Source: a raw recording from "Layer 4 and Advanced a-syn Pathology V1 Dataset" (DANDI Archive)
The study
Alpha-synuclein preformed fibrils, which seed Lewy-like aggregates, were injected into mouse primary visual cortex (V1), and neuronal calcium was imaged there in vivo months later. This mouse belongs to the advanced-stage group (Thy1-jRGECO1a, 11-13 months after injection). The file does not say whether it got fibrils or was a control.

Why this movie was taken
It is one of many runs collected to follow V1 activity. Live mouse 1222, 13 months after injection, two-photon imaging during a visual stimulation run (DG, read as drifting gratings; stimulus times not stored). jRGECO1a, a red calcium indicator in excitatory neurons, brightens when they fire; it does not label aggregates. Left: fluorescence. Right: rise above each pixel's 30th percentile in this clip, black 0% to white +19%; fine speckle is noise and embossed edges are tissue motion. The clip is an excerpt (raw frames 885-1484 of 1500, 10 per second), 0 to 59.6 s, 150 frames 0.4 s apart, each averaging 4 raw frames. Frames were rigidly aligned and smoothed in time and space, so brief or faint events are blunted. Bleaching is not corrected. Scale not recorded; the view may be rotated or mirrored.

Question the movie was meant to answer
Does fluorescence in this field change during the run and, if so, where, when and for how long?

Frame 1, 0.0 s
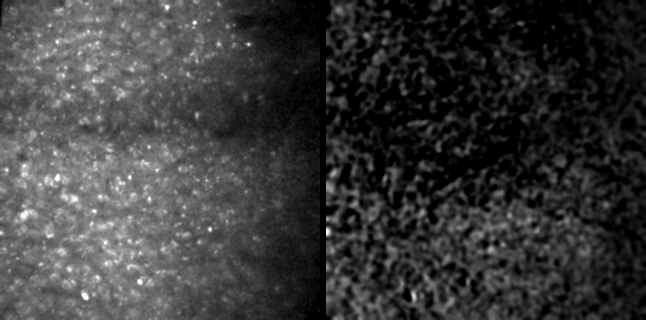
This is a patch of living mouse visual cortex, where excitatory neurons sit in a dense neuropil of dendrites and axons. When such a neuron fires, voltage-gated channels admit calcium, which binds jRGECO1a and brightens the cell within tens of milliseconds; extrusion and buffering then dim it. After visual responses the signal halves in about 0.1-0.2 s in Thy1-jRGECO1a mice [PMC6181368] and 0.4 s after viral expression [PMC4846379], so a signal lasting seconds needs continued firing. In healthy V1, drifting gratings drive subsets of orientation-tuned cells, and running raises many visual responses [PMC5030095]. The run asks whether and how this network still fires 13 months after injection, though we do not know whether this mouse received fibrils.

The resting fluorescence shows scattered cell bodies, some ring-like because the indicator is largely kept out of the nucleus, in hazy neuropil. The many compact bright points may be processes or indicator stored in lysosomes, as reported for jRGECO1a [PMC4846379]; they are neither aggregates nor proof of firing. The dark band crossing the tissue is probably the shadow of an overlying blood vessel.

The network looks quiet now: no cell body stands out clearly in the change map. Neuropil on one side of the band is faintly and diffusely raised, which could be weak shared activity, a slight focus shift or not-yet-bleached indicator. The paired light and dark edges beside the brightest cell indicate tissue movement.

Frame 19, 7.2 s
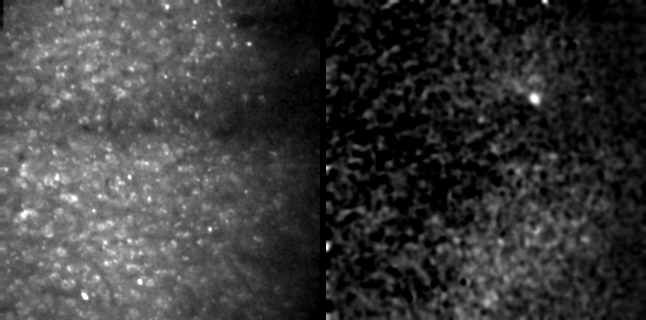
One small structure, probably a single neuron's cell body or a piece of dendrite, now brightens sharply, while the rest of the network stays near baseline. It lies in dim tissue near the shadowed band and was indistinguishable from its surroundings at 6.0 s, so the rise took little more than a second. Firing that admits calcium would explain so compact and abrupt a rise, and the absence of a paired dark edge favours it over simple sideways movement. The tissue also shifted, however: sharp points look smeared at 7.2 s and the aligned image's margin widened. The same structure moving into focus therefore remains possible. Decay over the next second or two would support a calcium transient.

The neuropil haze waxes, wanes and spreads from moment to moment with no steady trend. That weakens bleaching as its cause and fits small focus changes, perhaps from breathing, at least as well as shared activity. Without stimulus times, the bright event cannot be tied to a grating.

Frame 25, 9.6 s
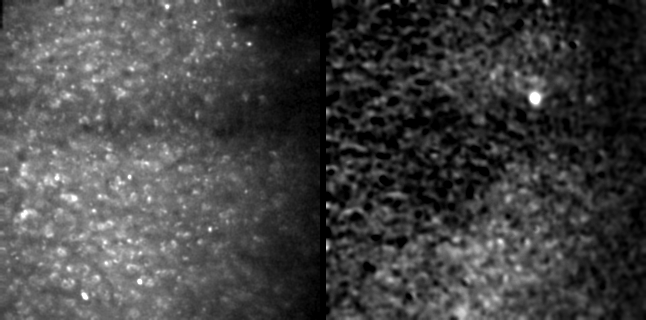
The same small structure beside the shadowed band stays bright instead of decaying. Its raw fluorescence climbs for about two seconds, reaching roughly 70% above rest at 8.4-8.8 s, then eases to about 55% by 9.6 s. A single burst of spikes should have largely faded within a second or two, so a neuron here is probably firing repeatedly, with new calcium entry offsetting extrusion and now slackening slightly. The decay I suggested as a test has not come. The structure holds its place while the motion texture around it changes direction, which weakens sideways movement as the cause. The image was softest at 7.6-8.0 s and is sharpening again by 9.6 s, yet the signal persists and the immediate surround rises only about 7%, so a general focus shift also explains it poorly. The change map is clipped at this cell, but the raw signal is not; the relative gain is large although the cell is dim at rest.

No other cell body clearly joins it, so activity remains sparse. On the far side of the band the neuropil haze weakens around 8.0 s, then builds again from 8.8 to 9.6 s. This could be shared dendritic and axonal input, but the tissue is also moving, so focus change is not excluded.

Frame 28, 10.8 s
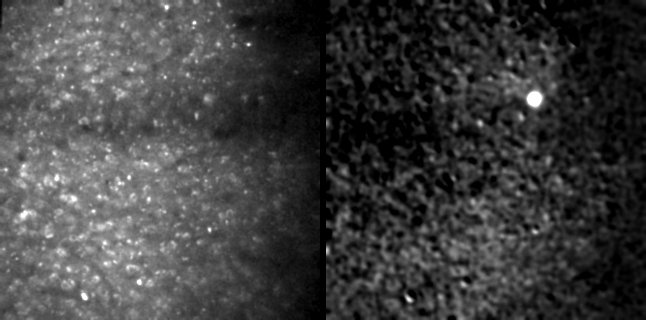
The neuron beside the shadowed band fires on, and probably harder: its jRGECO1a signal holds at 9.6-10.0 s, then broadens over 10.4-10.8 s. Fresh spikes are probably admitting calcium faster than the cell can clear it, more than three seconds after onset. In raw fluorescence it now emerges from the dim tissue as a soft, rounded body about as large as neighbouring cell bodies, which favours a soma over a piece of dendrite. The broadening partly reflects the clipped display, so the cell has not necessarily grown or recruited neighbours.

The neuropil haze on the far side of the band behaves differently, remaining strong at 10.0 s and fading by 10.8 s while the neuron climbs. One field-wide focus shift therefore explains the neuron poorly, though local depth movement is not excluded. The haze could be waning shared input or a focus change, since paired edges at bright points show the tissue shifting again by 10.4 s. No other cell body clearly joins in.

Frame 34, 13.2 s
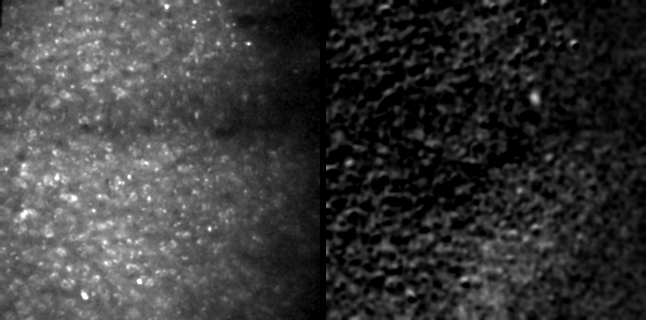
The neuron beside the shadowed band has probably stopped its sustained firing, or slowed sharply, and is now clearing calcium. Its jRGECO1a signal peaks at 11.2 s at about twice its resting fluorescence, is falling by 11.6 s, halves by about 12.4 s, drops out of saturation on the change map around 13.2 s and is down to about 20% above rest in that frame. The rounded soma also sinks back into the dim tissue in raw fluorescence. The whole response rose in two steps, to a first peak at 8.4-8.8 s and a higher one at 11.2 s with a dip at 9.6 s between, which fits two bouts of repeated spiking close together. The half-time of the fall, roughly a second, is several times the indicator's published half-decay after visual responses (about 0.1-0.4 s; PMC6181368, PMC4846379). Firing may therefore have tapered off instead of stopping at once, although slow clearance of a large calcium load and time-averaging could also stretch the fall.

A much smaller spot beside the soma is clearest at 10.8-12.0 s. It overlies a bright resting structure, rose earlier while the neuron was silent, and gains a dark partner as it fades, so tissue shift is likelier than calcium in a dendrite.

Late in the fall, the motion texture changes and the neuropil darkens along an oblique strip, while haze persists beyond it. That suggests tissue movement, which may exaggerate the final dimming, but the neuron's decline began earlier.

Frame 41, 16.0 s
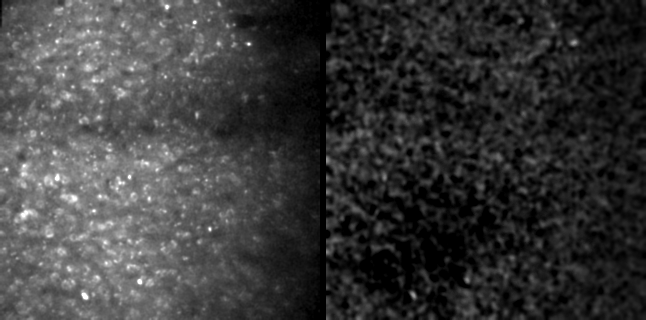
The neuron beside the shadowed band has returned to about its resting calcium level. Its last jRGECO1a remnant weakens at 13.6 s and blends into the change-map speckle by 14.4 s. In raw fluorescence a faint tail persists, with the soma still about 7% above its surroundings until 14.8 s and only 3-4% above by 15.2-16.0 s, within its usual fluctuation. There is no rebound. Because the soma keeps declining while the motion texture subsides, its fall was more than the movement seen at 13.2 s. Spiking has probably ceased or become too sparse to detect, with pumps and exchangers removing the remaining calcium.

The neuropil haze follows no such course. It strengthens beyond the band by 14.0-14.4 s, with a sharp limit along the band, then weakens there as the opposite side recovers by 16.0 s. This exchange suits tissue tilting through focus or a shifting vessel shadow better than one shared burst of activity, though local input cannot be excluded.

Two compact spots peak around 14.0-14.4 s, but they coincide with very bright resting structures, and one had a dark partner earlier, so movement is likelier than firing.

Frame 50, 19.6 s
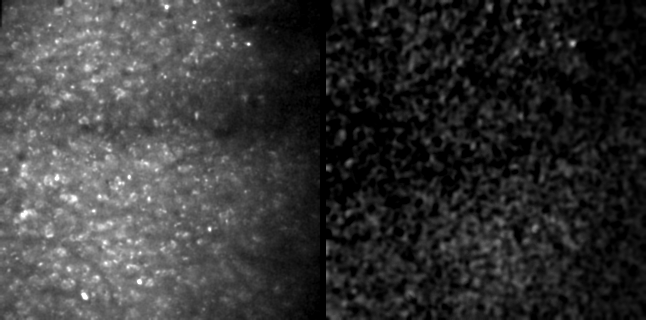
The network stays quiet: no cell body shows a compact, abrupt calcium rise, and the neuron beside the shadowed band does not resume detectable firing. Its long response therefore looks like an isolated episode so far, although brief or weak spiking would be missed.

The neuropil signal keeps moving around. Haze near the band fades between 16.8 and 17.2 s as a patch deeper on the far side strengthens with an oblique border. That patch weakens by 18.4 s, then returns broader and softer by 19.6 s. Local dendritic and axonal input could do this, but the alternation between regions without any responding soma again favours small tilts through focus or changing vessel shadow.

One bright point near the field's dim edge stays raised throughout, most clearly around 18.4-19.2 s. It matches a very bright resting structure, and neighbouring points rise faintly at 19.2 s, so a small focus change is likelier than sustained firing, though local calcium entry is not excluded.

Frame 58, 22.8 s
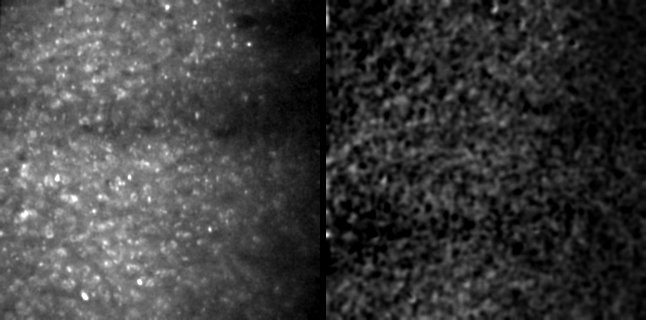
The network remains quiet at the level of cell bodies: no neuron shows a new abrupt calcium rise, and the one beside the shadowed band stays at baseline, now more than eight seconds after its signal was lost.

The neuropil signal rises broadly by 20.8 s, including tissue around the band, then drops sharply by 21.6 s as streaky motion texture appears, and recovers by 22.4 s. A darkening and rebound within about a second, accompanied by sideways tissue shift, is probably the cortex moving through focus, perhaps with a breath or body movement. Thin curved streaks along the band at 22.4-22.8 s suit displaced tissue or shadow edges. Shared synaptic input could add to the haze but cannot be separated here.

The raised point near the dim edge fades after 20.0 s, before the sharp drop. A compact spot beyond the band persists from 21.6 to 22.8 s, but it overlies a very bright resting structure, so movement is likelier than firing.

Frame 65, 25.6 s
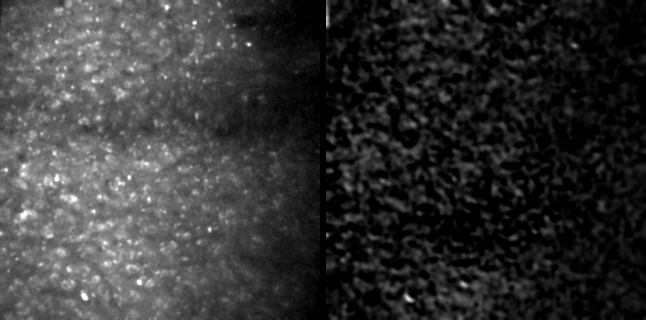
The network still shows no convincing new firing: no cell body brightens as a compact, rounded whole, and the neuron beside the shadowed band stays at baseline.

The neuropil signal again shifts between regions. A patch deep on the far side builds from 23.2 to 24.0 s while tissue along the band darkens. By 24.8 s that patch is gone, haze is returning around the band, and an adjoining strip on the far side is darkest at 25.2 s. The haze weakens again by 25.6 s. This reversal within about a second, with no responding soma, is more like tissue tilting through focus or a moving vessel shadow than a travelling wave of activity, although local synaptic input could contribute.

The brightest cell gains a thin crescent along one edge by 23.6 s, which persists to 25.6 s. Calcium entering a firing soma should brighten more than its rim, so the cell has probably been displaced slightly and stayed there. Nearby compact spots also overlie bright resting structures.

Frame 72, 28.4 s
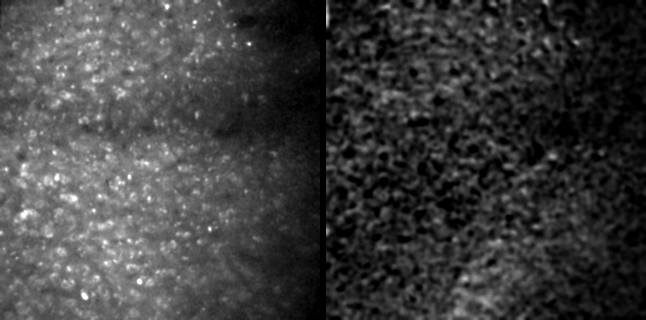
The network's cell bodies remain quiet: no soma shows a compact, sustained calcium rise, and nothing beside the shadowed band resembles the earlier firing. A faint oblique streak with a small spot appears along the band's edge at 28.0-28.4 s, but its elongated shape suits shifting tissue better than a filling soma.

The neuropil repeats its earlier alternation. Tissue around the band is darkest at 26.4 s while a deep far-side patch builds. By 27.2 s haze has returned around the band and the dark zone lies further into the far side. It fills in over 28.0-28.4 s as the deep patch rebuilds. This recurring sequence without responding somata favours rhythmic tissue movement or vessel pulsation over visual input. Possibly a heartbeat close to the 10-per-second frame rate is being sampled as slow drift, though synaptic input is not excluded.

The brightest cell's crescent weakens by 26.4 s and is lost by 28.4 s, so its displacement was temporary rather than lasting.

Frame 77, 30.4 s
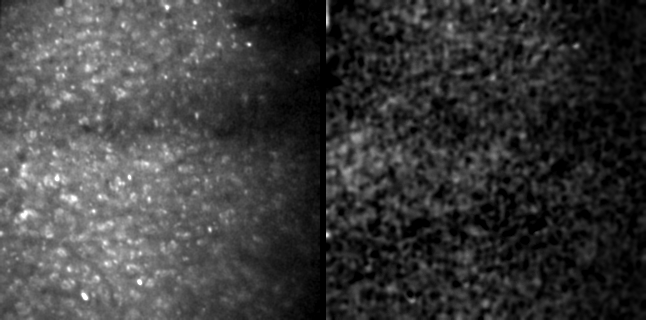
The network still shows no convincing firing: no soma brightens as a compact, sustained whole, and the neuron beside the shadowed band stays at baseline, about 16 seconds after its signal was lost.

The neuropil signal shifts again. The deep far-side patch breaks up from 28.8 s and is gone by 29.6 s, while streaky texture at 28.8-29.2 s shows the tissue sliding by a small fraction of a cell body. As that texture eases, haze returns, and by 30.4 s it is strongest in far-side tissue bordering the band. Because the patch fades as the cortex moves, a focus change or displaced vessel shadow is likelier than a loss of synaptic input, though weak local input could add to the later haze.

The haze in and beside the band keeps a fairly steady beat, cresting near 22.8, 25.2, 28.0 and 30.4 s at amplitudes of only 1-2%. Such regularity without somata favours a bodily rhythm, such as vessel pulsation sampled by the scan, over visual input. The deep patch is less regular and has not rebuilt by 30.4 s, so movement or another slow change probably adds to it there. A deep spot at 30.0 s overlies a very bright resting structure and fades within 0.4 s, which suits movement.

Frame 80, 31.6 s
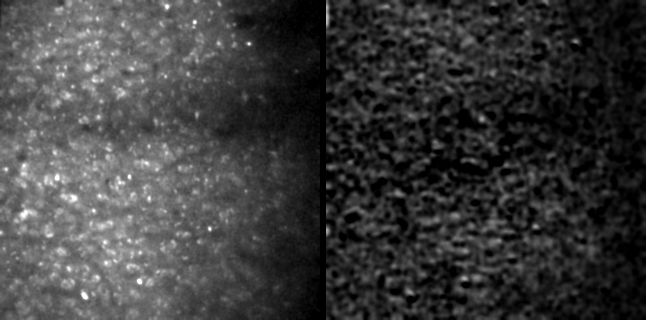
The cell bodies stay quiet: no soma brightens as a compact, sustained whole, and the neuron beside the shadowed band shows no clear return of its earlier firing. A small spot near the band at 31.6 s is flanked by dark edges and stands out only as the tissue slides, so displacement explains it better than a calcium rise.

The neuropil haze bordering the band weakens from 30.8 s and is largely gone by 31.2 s, when deeper far-side tissue brightens modestly. The deep patch therefore follows the band's crest at 30.4 s by a little under a second. A lag between bands of tissue is what pulsation caught at different moments of each scan would give, whereas a simple rise and fall of the whole cortex would move them together. Breathing, posture or weak synaptic input could still contribute.

By 31.6 s aligned streaks spread across the neuropil, and one bright far-side cell cluster gains a thin rim above a dark core. Firing would not darken that core, so the cluster has probably shifted sideways.

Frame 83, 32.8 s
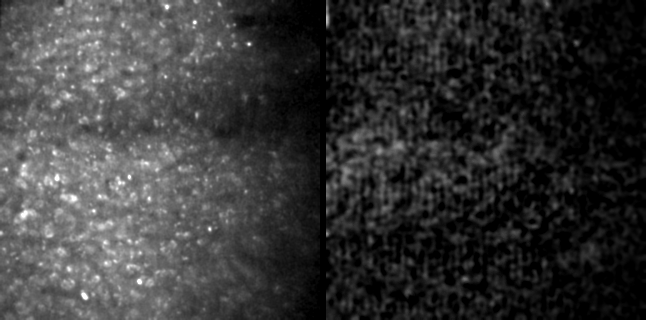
The cortex appears to be settling after its sideways shift, and no neuron fires detectably. The streaks that spread through the neuropil at 31.6 s ease from 32.0 s and are largely gone by 32.8 s. The far-side cluster's dark core shrinks and its rim disappears over the same interval, so that cluster was temporarily displaced, as suspected, rather than responding with calcium. The small spot near the band also fades by 32.4 s without developing into a rounded soma, and the earlier responder stays at baseline.

As the tissue settles, neuropil bordering the band brightens over 32.4-32.8 s while deeper far-side tissue darkens, reversing the pattern at 31.6 s. This again suits tilt through focus, although weak synaptic input to the border region could contribute. Two soft spots within that haze at 32.8 s are too faint and brief to call firing. The fine parallel stripes are too regular to be dendrites and are probably scan or detector pattern.

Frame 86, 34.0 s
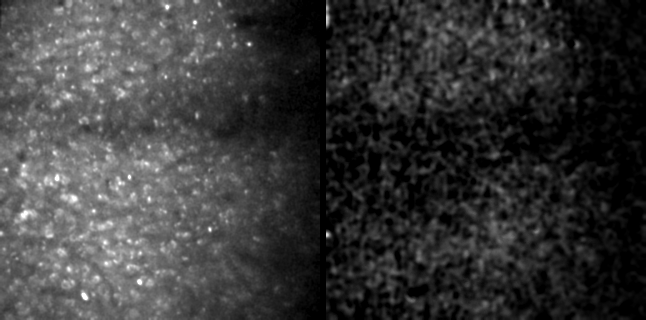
The neuropil reverses its pattern again, and no neuron fires detectably. Haze bordering the shadowed band weakens at 33.2 s and is largely gone by 33.6 s. By 34.0 s that border and the band are darkest, while neuropil on the near side and deep on the far side has brightened together. A simple tilt should raise one end and lower the other, so my tilt explanation fits this phase poorly. A widening or shifting vessel shadow, or tissue bending unevenly through focus, fits better. Pulsation during each scan could also produce such bands. Synaptic input could contribute, but no cell body responds with it.

Several points near the dim edge on the near side emerge at 33.2 s and persist to 34.0 s. They match very bright resting structures and rise with the surrounding haze, so a shared focus change is likelier than firing. The earlier responder stays at baseline.

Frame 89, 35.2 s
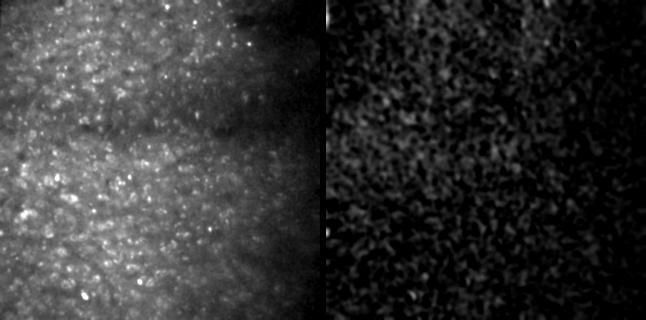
The neuropil pattern reverses again, and no neuron fires detectably. The deep far-side haze is still present at 34.4 s, fades by 34.8 s and is largely gone by 35.2 s, while tissue in and bordering the shadowed band fills in. The darkest stretch of far-side tissue therefore now lies well away from the vessel shadow, so a widening shadow alone, which I favoured at 34.0 s, no longer suffices. Uneven bending through focus, or pulsation sampled at different points of each scan, would explain the shift better. A change in synaptic input is possible, but no soma accompanies it.

A small spot within the band emerges at 34.4 s and persists, somewhat weaker, at 35.2 s. It overlies a bright resting structure and stays weak, so a focus change is likelier than firing, though slight calcium entry is not excluded. The brightest cell gains only a thin edge, again suggesting displacement, and the points near the dim edge fade with their surrounding haze.

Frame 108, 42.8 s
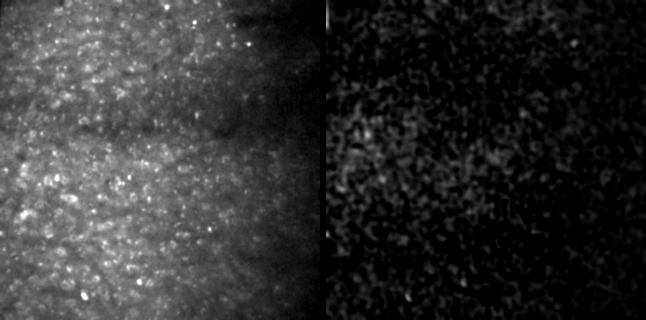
No neuron fires detectably in this interval. No cell body brightens as a compact, sustained whole, and the earlier responder stays at baseline, so its prolonged response remains the only convincing one so far.

The main change is shared by the whole field. Fluorescence crests nearly everywhere at about 36.0 s, then drops by roughly 2.5% within a second and does not regain its former level by 42.8 s. Bleaching is too gradual to cause so sharp a step. A lasting shift in depth or a larger blood volume absorbing light would fit, and so could a change in laser output; a fall in shared synaptic input is possible, but no soma accompanies it.

The regional alternation continues on top of this. The haze leaves the band by 36.4 s for the near side and deep far side, then returns around the band by 37.6 s. Nearly the whole field is dim around 38.8-39.2 s; haze around the band is strong again by 40.0-40.4 s, almost gone at 41.6 s and partly back at 42.8 s. These crests are again two to three seconds apart, so the rhythm seems to have survived the drop.

At 42.8 s a compact spot appears at the near side's dim edge, overlying a very bright resting structure, so displacement is likelier than firing. A faint spot within the band's haze is too weak to interpret.

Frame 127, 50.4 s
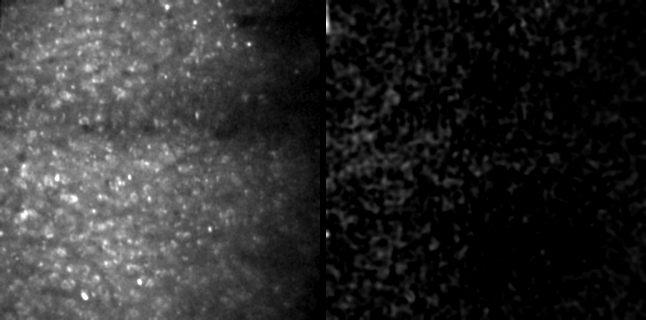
No cell body shows a clear calcium response, and the earlier responder stays at baseline, although brief transients could be missed.

The neuropil haze moves as before. At 44.0 s it lies on both sides of the band with a dark zone between, and by 45.2 s it is confined to the band's brighter end. It is weak almost everywhere at 46.4 s, broad again at 48.0-49.2 s and reduced by 50.4 s, when deep far-side tissue is darkest. Its crests in the band still come two to three seconds apart, which bleaching cannot produce. The recovery is only partial, though: even at 48.0 s the field stays below its level before the abrupt drop near 36 s, so bleaching may add a slow decline. Depth movement, pulsation or changing blood absorption still fits best, though shared synaptic input could contribute. The brightest cell gains an edge at 45.2 s and again faintly at 49.2 s, which suits displacement.

One soft near-side spot is faintly visible at 46.4, 49.2 and 50.4 s. It overlies a bright resting cell cluster and barely exceeds the speckle, so refocusing is likelier than weak firing.

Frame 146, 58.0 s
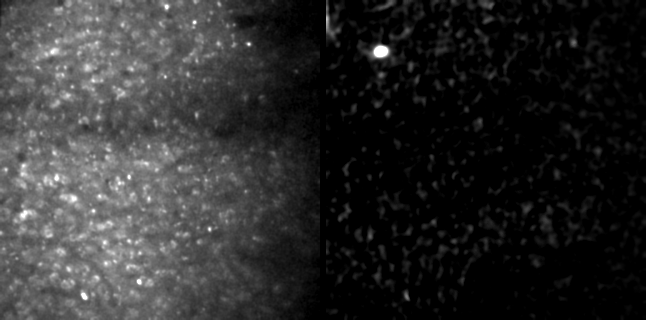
A second neuron now fires strongly, well away from the earlier responder, in brighter near-side tissue. Its jRGECO1a signal has no precursor at 54.4 s, is about 22% above rest by 55.6 s, peaks near 73% at 56.4-56.8 s and has eased to about 48% at 58.0 s. Lasting over two seconds, this probably reflects repeated spiking, densest in the first second, with calcium entry now slowing. The change map is clipped at the soma, but the raw fluorescence shows the peak.

Several thin processes radiate from the soma at 56.0-56.8 s, brightest at 56.4 s, and are mostly lost by 57.6 s while the soma stays bright. These are probably proximal dendrites, where back-propagating spikes can admit calcium; their smaller volume should clear calcium faster, which would explain the earlier loss. Because they point in several directions, sideways smear explains them poorly.

The soma holds its place without a dark partner. Fine detail across the tissue softens to a minimum around 55.2-56.0 s, so the cortex was moving as the response began, perhaps with the animal's own movement. Similar softening near 22 and 44 s lit no cell, and this signal outlasts it, so focus shift is an unlikely cause. The neuropil rises only 1-2% at about 54.8 s and falls again as the neuron brightens, so no strong network event accompanies it. The earlier responder stays at baseline. Firing here is therefore sparse but not confined to one cell.

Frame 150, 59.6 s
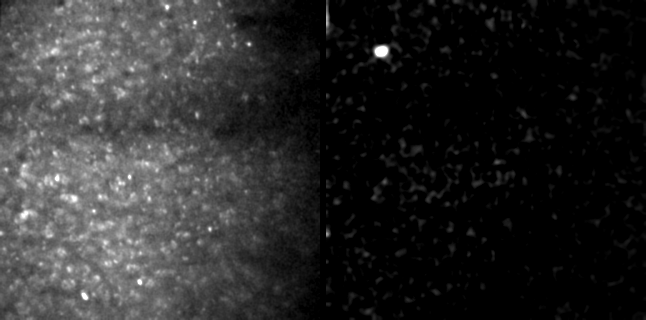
The second neuron keeps firing, more weakly, as the clip ends about four seconds after its rise. Its raw jRGECO1a signal fell from its peak of about 73% above rest to 48% by 58.0 s, then levels off at 45-47% through 59.2 s and is about 40% at 59.6 s. Clearance alone should keep lowering the signal, and the first neuron's signal fell by half in about a second. This shelf therefore suggests that fresh calcium entry roughly balances extrusion until 59.2 s and may be slackening at the very end. The soma stays compact and its dendrites do not reappear, which fits a lower firing rate than at the peak. The return to baseline is not recorded, so its duration cannot be compared fully with the first neuron's roughly eight seconds from rise to loss.

The neuropil stays dim and no other soma joins, including the earlier responder. A faint edge on the brightest cell fades by 59.2 s, which again suits displacement.

Over the minute, two separate neurons fired convincingly, about 48-49 seconds apart, against haze dominated by probable tissue movement and pulsation. Without stimulus times or treatment identity, neither response can be assigned to gratings or alpha-synuclein pathology.

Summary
In this V1 field, firing excitatory neurons admit calcium, which brightens jRGECO1a until pumps and exchangers clear it. Most cell bodies stayed quiet for the whole minute. One neuron beside the shadowed band began to rise between 6.0 and 7.2 s. It reached about 70% above rest at 8.4-8.8 s, dipped to 55% at 9.6 s, peaked at about twice its resting level at 11.2 s, halved in about a second and faded from the change map by 14.4 s. It never detectably resumed. A second neuron, in brighter near-side tissue, rose between 55.2 and 55.6 s, peaked near 73% at 56.4-56.8 s, then held a shelf of about 45% from 58.0 to 59.2 s and was still 40% up at 59.6 s. Thin processes, probably proximal dendrites, lit up around it at 56.0-56.8 s and faded before the soma. Both responses outlasted what one brief burst should leave, so repeated spiking is likely, in two bouts in the first cell.

The neuropil haze changed by only a few percent. In the band it rose and fell about every 2.4 s, with deeper tissue lagging, which suits pulsation or movement sampled by the scan better than visual input. At 36.0-36.8 s the whole field dropped by about 2.5% and did not recover fully; a depth shift, blood absorption or laser output could explain so abrupt a step, and bleaching may add to the later slow decline. Weak synaptic input could contribute throughout.

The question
Yes, fluorescence changes, and the movie answers the question partly. Two compact somatic responses are convincing: one beside the band from about 6.5 to 14 s (7.2-13.2 s frames, back near rest at 16.0 s), the other on the near side from about 55.5 s to the clip's end (55.6-59.6 s frames). The second's duration is unknown because its decay is not recorded. The change map clips both peaks, but raw fluorescence recovers them. Diffuse neuropil changes are also present, as 16.0, 28.4 and 35.2 s show, with the field-wide drop near 36.5 s, but tissue movement and pulsation prevent reading them as activity. In another run from this mouse, two months earlier and in a different-looking field, many somata rose by more than 20% and the whole field by up to about 12%, so large shared activity would probably have been seen here. Averaging may hide brief or faint spiking. Without stimulus times or treatment identity, neither response can be linked to gratings or pathology.

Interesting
1. Both responses were prolonged and apparently solitary. They could reflect sustained tuned drive, spontaneous burst trains or abnormal excitability; in somatosensory cortex, fibril-injected mice showed raised spontaneous activity after nine months [PMC8643497]. Another run of this mouse at the same age also shows one cell staying bright for over ten seconds. I am fairly sure of the long signals, but unsure of the cause. Aligning traces to stimulus times, repeating gratings and comparing fibril with control mice would help; targeted electrical recording would show the spiking.

2. The first neuron was almost invisible at rest, so inactive cells may be missed when cells are chosen by resting brightness. Low indicator expression, low resting calcium or shading by a vessel could explain this. I am confident that it was dim, but not why. Activity-based cell detection and a structural label could separate these.

3. Both responses began as the image softened, a sign that the cortex was moving. Running raises responses of many V1 excitatory neurons during visual stimulation [PMC5030095], so the animal's own movement may have helped to drive these cells. Confidence is low: there are only two cases, and similar softening near 22 and 44 s recruited no cell. Running and pupil records, with a calcium-insensitive fluorophore to remove depth shifts, would test this.

